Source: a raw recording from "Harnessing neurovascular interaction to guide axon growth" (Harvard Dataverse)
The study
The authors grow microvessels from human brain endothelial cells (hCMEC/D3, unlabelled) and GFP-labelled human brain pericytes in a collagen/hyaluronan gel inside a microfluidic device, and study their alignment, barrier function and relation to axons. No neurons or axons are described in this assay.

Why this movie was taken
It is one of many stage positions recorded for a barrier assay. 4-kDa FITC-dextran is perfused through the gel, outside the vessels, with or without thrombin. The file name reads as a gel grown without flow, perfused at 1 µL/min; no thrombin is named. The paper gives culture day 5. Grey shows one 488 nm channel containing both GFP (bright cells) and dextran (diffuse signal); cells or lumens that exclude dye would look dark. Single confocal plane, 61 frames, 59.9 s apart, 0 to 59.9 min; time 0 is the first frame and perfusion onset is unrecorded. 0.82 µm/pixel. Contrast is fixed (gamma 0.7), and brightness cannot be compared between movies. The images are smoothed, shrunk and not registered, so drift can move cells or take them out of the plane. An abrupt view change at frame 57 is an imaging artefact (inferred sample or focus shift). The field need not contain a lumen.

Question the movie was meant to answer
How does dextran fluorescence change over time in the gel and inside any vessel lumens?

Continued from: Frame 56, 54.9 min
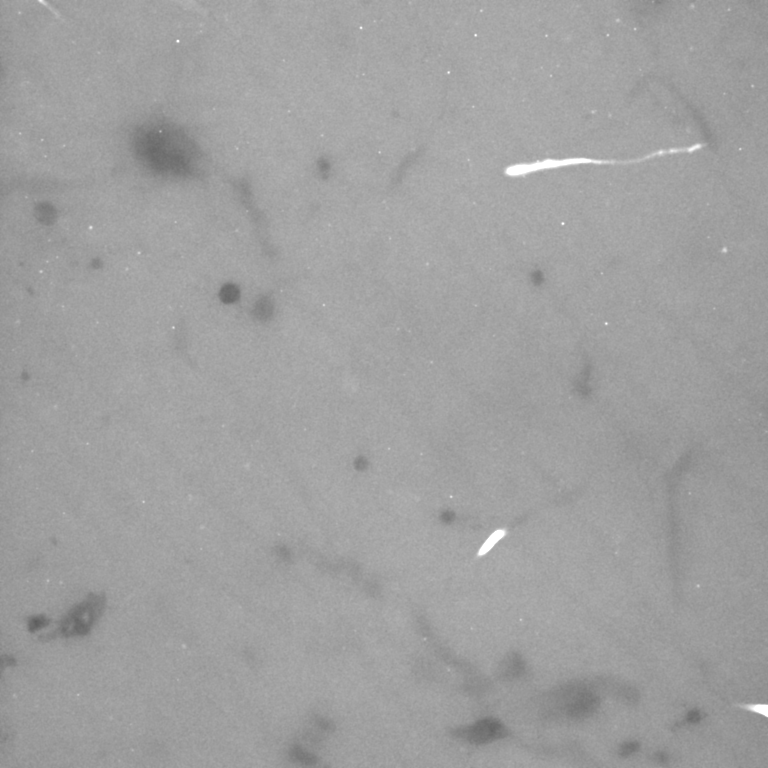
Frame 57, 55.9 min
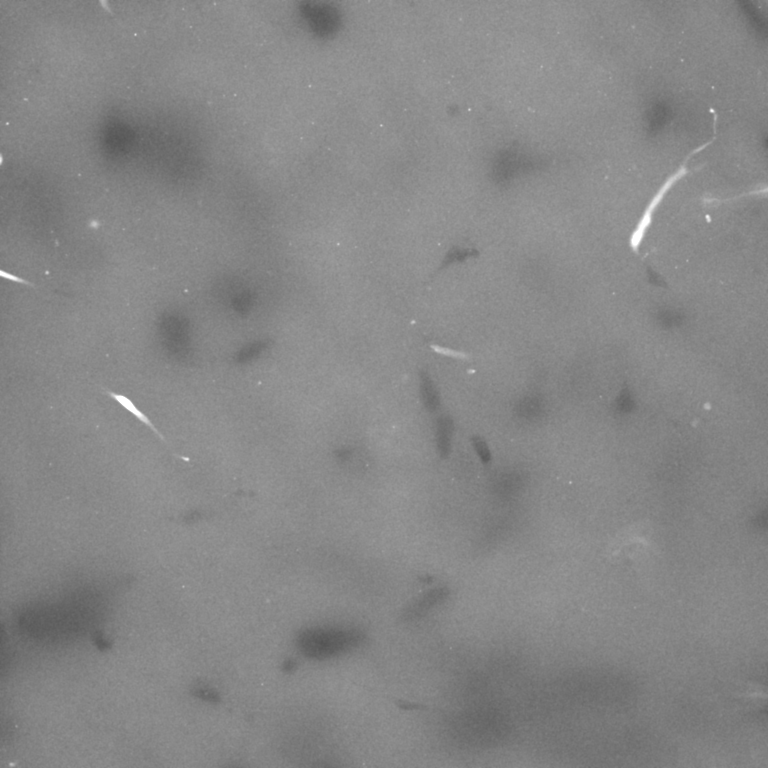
The gel is now seen at a different depth: within one minute every in-focus pericyte and unlabelled cell is replaced, far too fast for migration or remodelling. Several broad, blurred dark regions lie where the large blurred patch, the branched cluster and the patches near the spindle-shaped pericyte were, so the plane has probably moved in depth while staying over much the same spot. The dimmer diffuse signal therefore cannot be read as dextran washing out, and the plateau record ends at 54.9 min.

Here too, unlabelled cells remain darker than the dextran-filled gel, so exclusion was not peculiar to the first plane. More of them are elongated, as spread cells would be. Two lie end to end over roughly 75 µm with a third beside them, possibly a short endothelial cord. The broad dark regions that match earlier cells are probably their out-of-focus shadows; the others could be cell clusters or dye-excluding tubes, but no wall is resolved.

The pericytes are again slender, with long processes. One ends close to a small unlabelled cell, so contact is possible, though overlap in depth would look the same.

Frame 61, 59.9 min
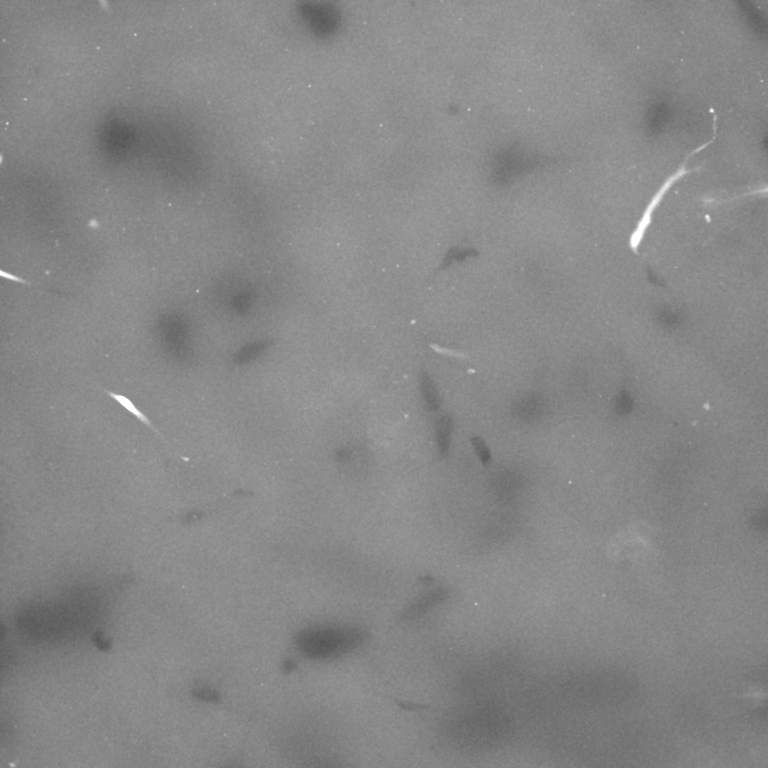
The gel keeps a steady dextran level in this second plane: the diffuse signal barely changes over four minutes. The unlabelled cells still exclude dye. The broad dark regions neither fill nor gain a resolved wall; those that match cells of the first plane are probably out-of-focus shadows, and the end-to-end pair remains only a possible cord.

The pericytes stay in place. The short one dims and the spindle-shaped one loses the thin link to its bright tip, while faint unlabelled strands sharpen nearby. Such opposite changes favour slight focus drift over retraction.

Fluid still moves here: specks tend to step about 40 µm per minute away from the entry side, faster than in the last minutes of the first plane. Flow may differ with depth or have recovered; a few minutes cannot tell. One speck heading for the end-to-end cells then almost stops, perhaps lodging in the matrix, but similar specks make tracking uncertain.

Overall, the recording shows rapid, then slowing gel loading; without a resolvable lumen, it cannot show whether the endothelial barrier holds.

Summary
The gel behaves as an open, porous matrix that human brain pericytes and unlabelled cells displace. Pericyte GFP and FITC-dextran share one channel, so a cell shows bright or dark depending on how its GFP compares with the surrounding dye. At 0 min the gel holds little dextran, clearly graded from the entry side. It loads rapidly until about 5 min, with smaller steps from 6 min, then climbs slowly and almost steadily from about 20 to 41 min before stopping within a few minutes. Bright specks drift away from the entry side at about 60 µm per minute until about 39 min, slowing to about 15 µm per minute by 47 min. Loading thus stops as flow weakens, so the plateau may mark reduced delivery as well as balance with the supply. Most round and elongated unlabelled cells stay darker than the gel, consistent with intact membranes.

Several faint GFP cells and processes at 0 min occupy the same places as dark strands from 11.0 min onward, including the far-side fork and the strands at the tips of the spindle-shaped and long pericytes. These are probably weakly labelled or out-of-plane pericytes excluding dextran, not endothelial processes. At 55.9 min the view jumps, probably to another depth over the same spot; this second plane stays steady to 59.9 min.

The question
The movie answers partly. For the gel, it answers clearly: dextran fluorescence rises steeply from about 2 to 5 min, more slowly to about 41 min, and is level by 46-54.9 min. The values after 55.9 min belong to a different plane and do not show washout. For lumens, it does not answer: no frame resolves an endothelial wall around a lumen. Dark objects at 4.0, 27.0 and 50.9 min could be solid cells, and the branched cluster's pale pocket could be trapped gel. Some broad dark regions at 59.9 min are probably out-of-focus cells of the first plane. Neither an intact nor a leaky barrier can be inferred, and this field offers no thrombin comparison.

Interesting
1. Faint pericytes turn from bright to dark in place (0 to 27.0 min). Dextran probably outshines their GFP while their volume excludes it; I am fairly confident for the far-side fork, less for thin processes. Masking does not explain the pericyte at the far-side edge, whose tip loses its own signal through focus, tilt or retraction. A red-shifted dextran, with an endothelial marker and z-stacks, would test it.

2. One round cell near the large blurred patch pales steadily, from about 0.6 of the gel signal at 4 min to about 0.77 by 35 min, then holds, while its darkest neighbour only goes from about 0.50 to 0.57. Its outline does not shrink, so slow dye uptake or a damaged membrane is plausible, but focus drift could contribute; confidence is low to moderate. Z-stacks with a viability dye, and dye washout at 4 °C versus 37 °C, would separate these.

3. Dye loading and speck drift fade together (about 39-47 min). Slow flow through the pores, at roughly 1 µm/s and then 0.2-0.3 µm/s, fits the shared direction of many specks; confidence is moderate for flow and low for its cause, which could lie in the pump, the pressure or the gel. Tracking inert beads at second intervals while logging pressure, with perfusion on and off, would test it.

